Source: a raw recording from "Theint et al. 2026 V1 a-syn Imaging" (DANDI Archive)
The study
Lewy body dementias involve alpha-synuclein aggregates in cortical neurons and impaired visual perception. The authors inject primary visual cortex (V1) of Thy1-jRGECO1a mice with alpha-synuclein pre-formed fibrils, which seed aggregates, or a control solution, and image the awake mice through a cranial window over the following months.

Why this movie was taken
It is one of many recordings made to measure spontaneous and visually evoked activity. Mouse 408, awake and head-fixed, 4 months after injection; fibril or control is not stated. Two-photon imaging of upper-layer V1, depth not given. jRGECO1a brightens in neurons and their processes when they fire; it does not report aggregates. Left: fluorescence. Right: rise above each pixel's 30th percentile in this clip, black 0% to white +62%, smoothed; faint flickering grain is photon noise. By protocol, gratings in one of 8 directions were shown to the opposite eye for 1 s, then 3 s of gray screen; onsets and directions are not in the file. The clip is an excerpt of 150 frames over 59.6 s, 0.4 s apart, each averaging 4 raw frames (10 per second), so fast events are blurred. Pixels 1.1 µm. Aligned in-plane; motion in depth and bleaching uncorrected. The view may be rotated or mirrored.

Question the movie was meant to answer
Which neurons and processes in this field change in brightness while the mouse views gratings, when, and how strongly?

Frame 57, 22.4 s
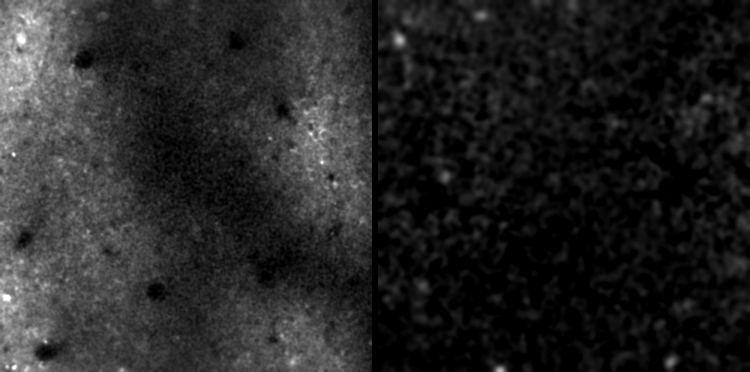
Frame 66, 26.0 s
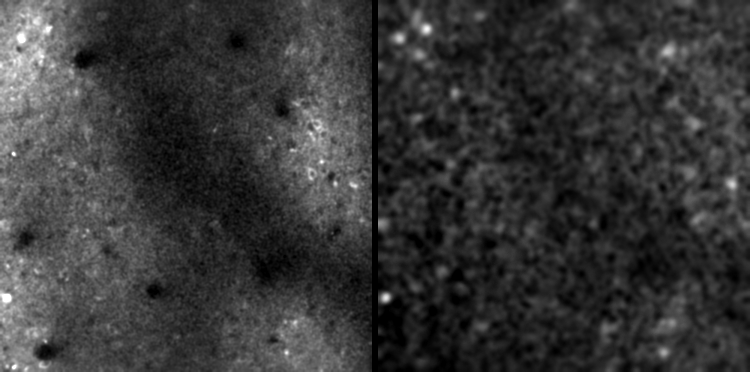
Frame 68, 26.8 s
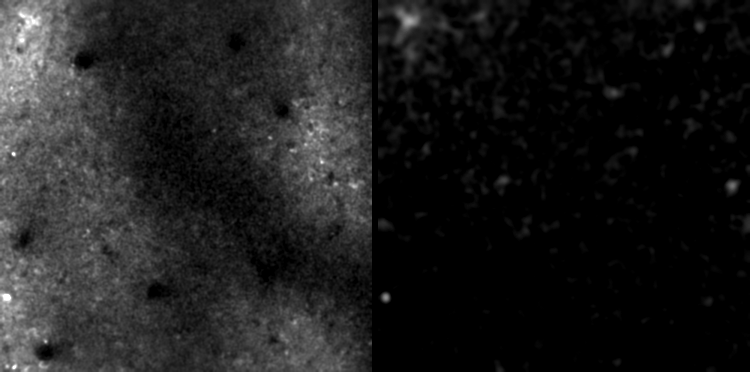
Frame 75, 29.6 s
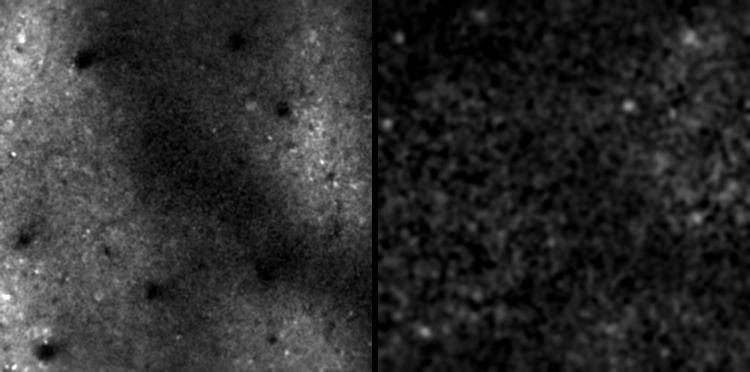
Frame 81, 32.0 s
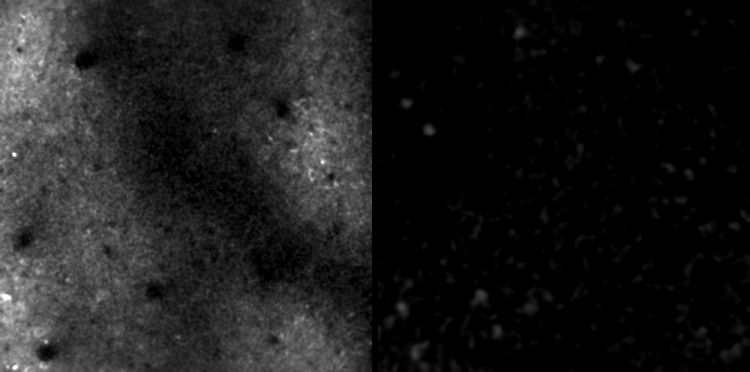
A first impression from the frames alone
One cluster neuron repeatedly fires in the gap between lifts, not with them. Seen: the close-ups place activity at the same position at 20.4, 25.2, 28.8, 45.6 and 57.6 s, so several bursts the notes credit to cluster somata are probably one cell. All fall about 2.4 to 3.6 s after the preceding lift begins, and two (25.2 and 57.2–57.6 s) are 32 s apart and just precede a strong lift. If the lifts mark gratings, this neuron fires in late gray screen. Inference: it could be released from suppression by the stimulus, give a delayed off-response, or anticipate the next grating in a regular 4 s schedule. Its firing before two of the strongest lifts makes anticipation worth testing, but spontaneous bursting on few events remains possible.

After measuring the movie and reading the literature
One neuron fires between stimuli, not with them
In one mouse viewing gratings, by protocol every four seconds, one visual-cortex cell had nine bursts in a minute, all peaking two to three and a half seconds after the field-wide brightening; why it does so is untested, and nothing shows that it predicts the next grating.

Missing first: grating onsets, omitted or jittered gray, running, pupil and the rest of the recording were not available, so the cause of this firing is untested. Tests against it: shuffling burst intervals gives p = 0.064 to 0.18, the first 20 s alone give p = 0.17, and the one other usable movie shows no late spot, 0 of 7.

What is seen: one ring-shaped soma produced nine burst peaks in a minute, and 9 of 9 lie 2.0-3.6 s after the field-wide lift. Images of the brightening match across bursts (r 0.83-0.93), so the first reader was right that this is one cell; at 25.2 s a separate neighbour also fires.

Lifts recur every 4 s, and only their spatial pattern repeats after eight cycles (p = 0.0002). I infer that lifts are grating responses in a fixed direction order.

The cell locks to 4.0 s (p = 0.003) and not to six other periods (p = 0.45-0.82); 0.8-1.6 s after the lift it has 1 bright frame against 8.1 expected (p = 0.006). Odd and even cycles agree.

Anticipation fails the tests possible here: burst size does not relate to the next lift (rho 0.12, p = 0.68). A driven off-response would start over a second after the inferred offset, and no 32 s repeat is detected (r 0.16, p = 0.35), though seven pairs give little power. I favour a cell not driven by gratings, quiet during and just after each response and bursting in gray (about 50%). Its fall after strong lifts (rho -0.54) is not shared by other late spots (median +0.07), so graded suppression is not a rule.

Other spots: 27 of the 55 locked spots in this field peak late. That equals an even spread over the cycle, so it is not a late preference; the unequal parts are the lift itself and a gap just after it.

Raw data handling: averaging four frames blurs onset by up to 0.4 s, too little to move a burst by 2 s. Alignment residuals are at most 0.25 px and flat over the cycle. Depth motion is uncorrected, but a ring brightening beside steady puncta argues against it. The 60 s excerpt is the real limit: nine bursts, seven cycle pairs.

The source paper could not be opened. The nearest opened paper, PMC10849505, already describes V1 cells timed within gray, present before training. One more example is left as new, with no link to a-synuclein.

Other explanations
1. Spontaneous bursting that falls late by chance: about 20%. For: 9 events, interval-shuffle p = 0.064-0.18, first 20 s p = 0.17. Against: period-specific locking and the quiet window.

2. Delayed off-response or rebound from the preceding grating: about 20%. For: slow late V1 reactivation exists (PMC4537103). Against: it would start more than 1 s after the inferred offset, and a direction-tuned one should repeat at 32 s; this cell's late amplitude does not detectably (r = 0.16, p = 0.35; a lift-locked neighbour gives 0.84, p = 0.009). With 7 cycle pairs this is weak, and an untuned rebound is not excluded.

3. Anticipation: about 4%. Against: late amplitude does not relate to the next lift (rho 0.12, p = 0.68), peaks scatter over 1.6 s, and across 27 late spots the median relation to the next lift is -0.29, the wrong sign. The omitted or jittered gray test cannot be run.

4. Clock misassigned (lift is an off-response): about 5%. Against: only the lift pattern repeats at 8 cycles.

5. Artefact: about 1%. Residual in-plane shift is at most 0.25 px and flat over the cycle; a ring-shaped soma brightens while nearby puncta do not.

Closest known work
Nearest: PMC10849505 (opened). Layer 2/3 mouse V1, two-photon, grating sequences separated by 800 ms gray: cells with preferred times in gray, including a group ramping toward its end, present before training. Same: activity timed within gray. Differs: shorter gray, four-grating sequences over days, no synuclein model. Left as new: only that one cell in a 1 s / 3 s schedule does this 2.0-3.6 s after the lift.

PMC4537103 (opened): brief grating flashes evoke a late V1 reactivation lasting about 2 s. Same: activity well after the stimulus. Differs: whole-cell and LFP, orientation selective, the LFP form not evident for flashes over 200 ms.

PMC8643497 (opened by keyword): cortical a-synuclein model with raised spontaneous and whisking transients; no grating work in the passages returned.

PMC7092962 (abstract only): two-photon studies of mouse V1 consistently find only about half of neurons responding to gratings, and the share is lower in superficial layers.

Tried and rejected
Anticipation: no relation to the next lift. Neuropil over-subtraction: same phase at weights 0-1. Different cells mistaken for one: increment images agree. Slow trends mimicking locking: 0 locked spots at six wrong periods. Direction tuning of this cell from its lift amplitude (lag-8 r 0.8-0.86): this comes from two bursts spilling into the next lift. A common stimulus clock from raw frame 0: rejected, the lift phase differs between the main movie and 5715. Screen light leak: the lift scales mostly with brightness plus a small constant. A late-preferring majority: rejected, 27 of 55 equals the even expectation. Graded suppression by the previous lift as a general rule: not supported. Odd/even phase pattern in 5990 and 5997: unexplained.

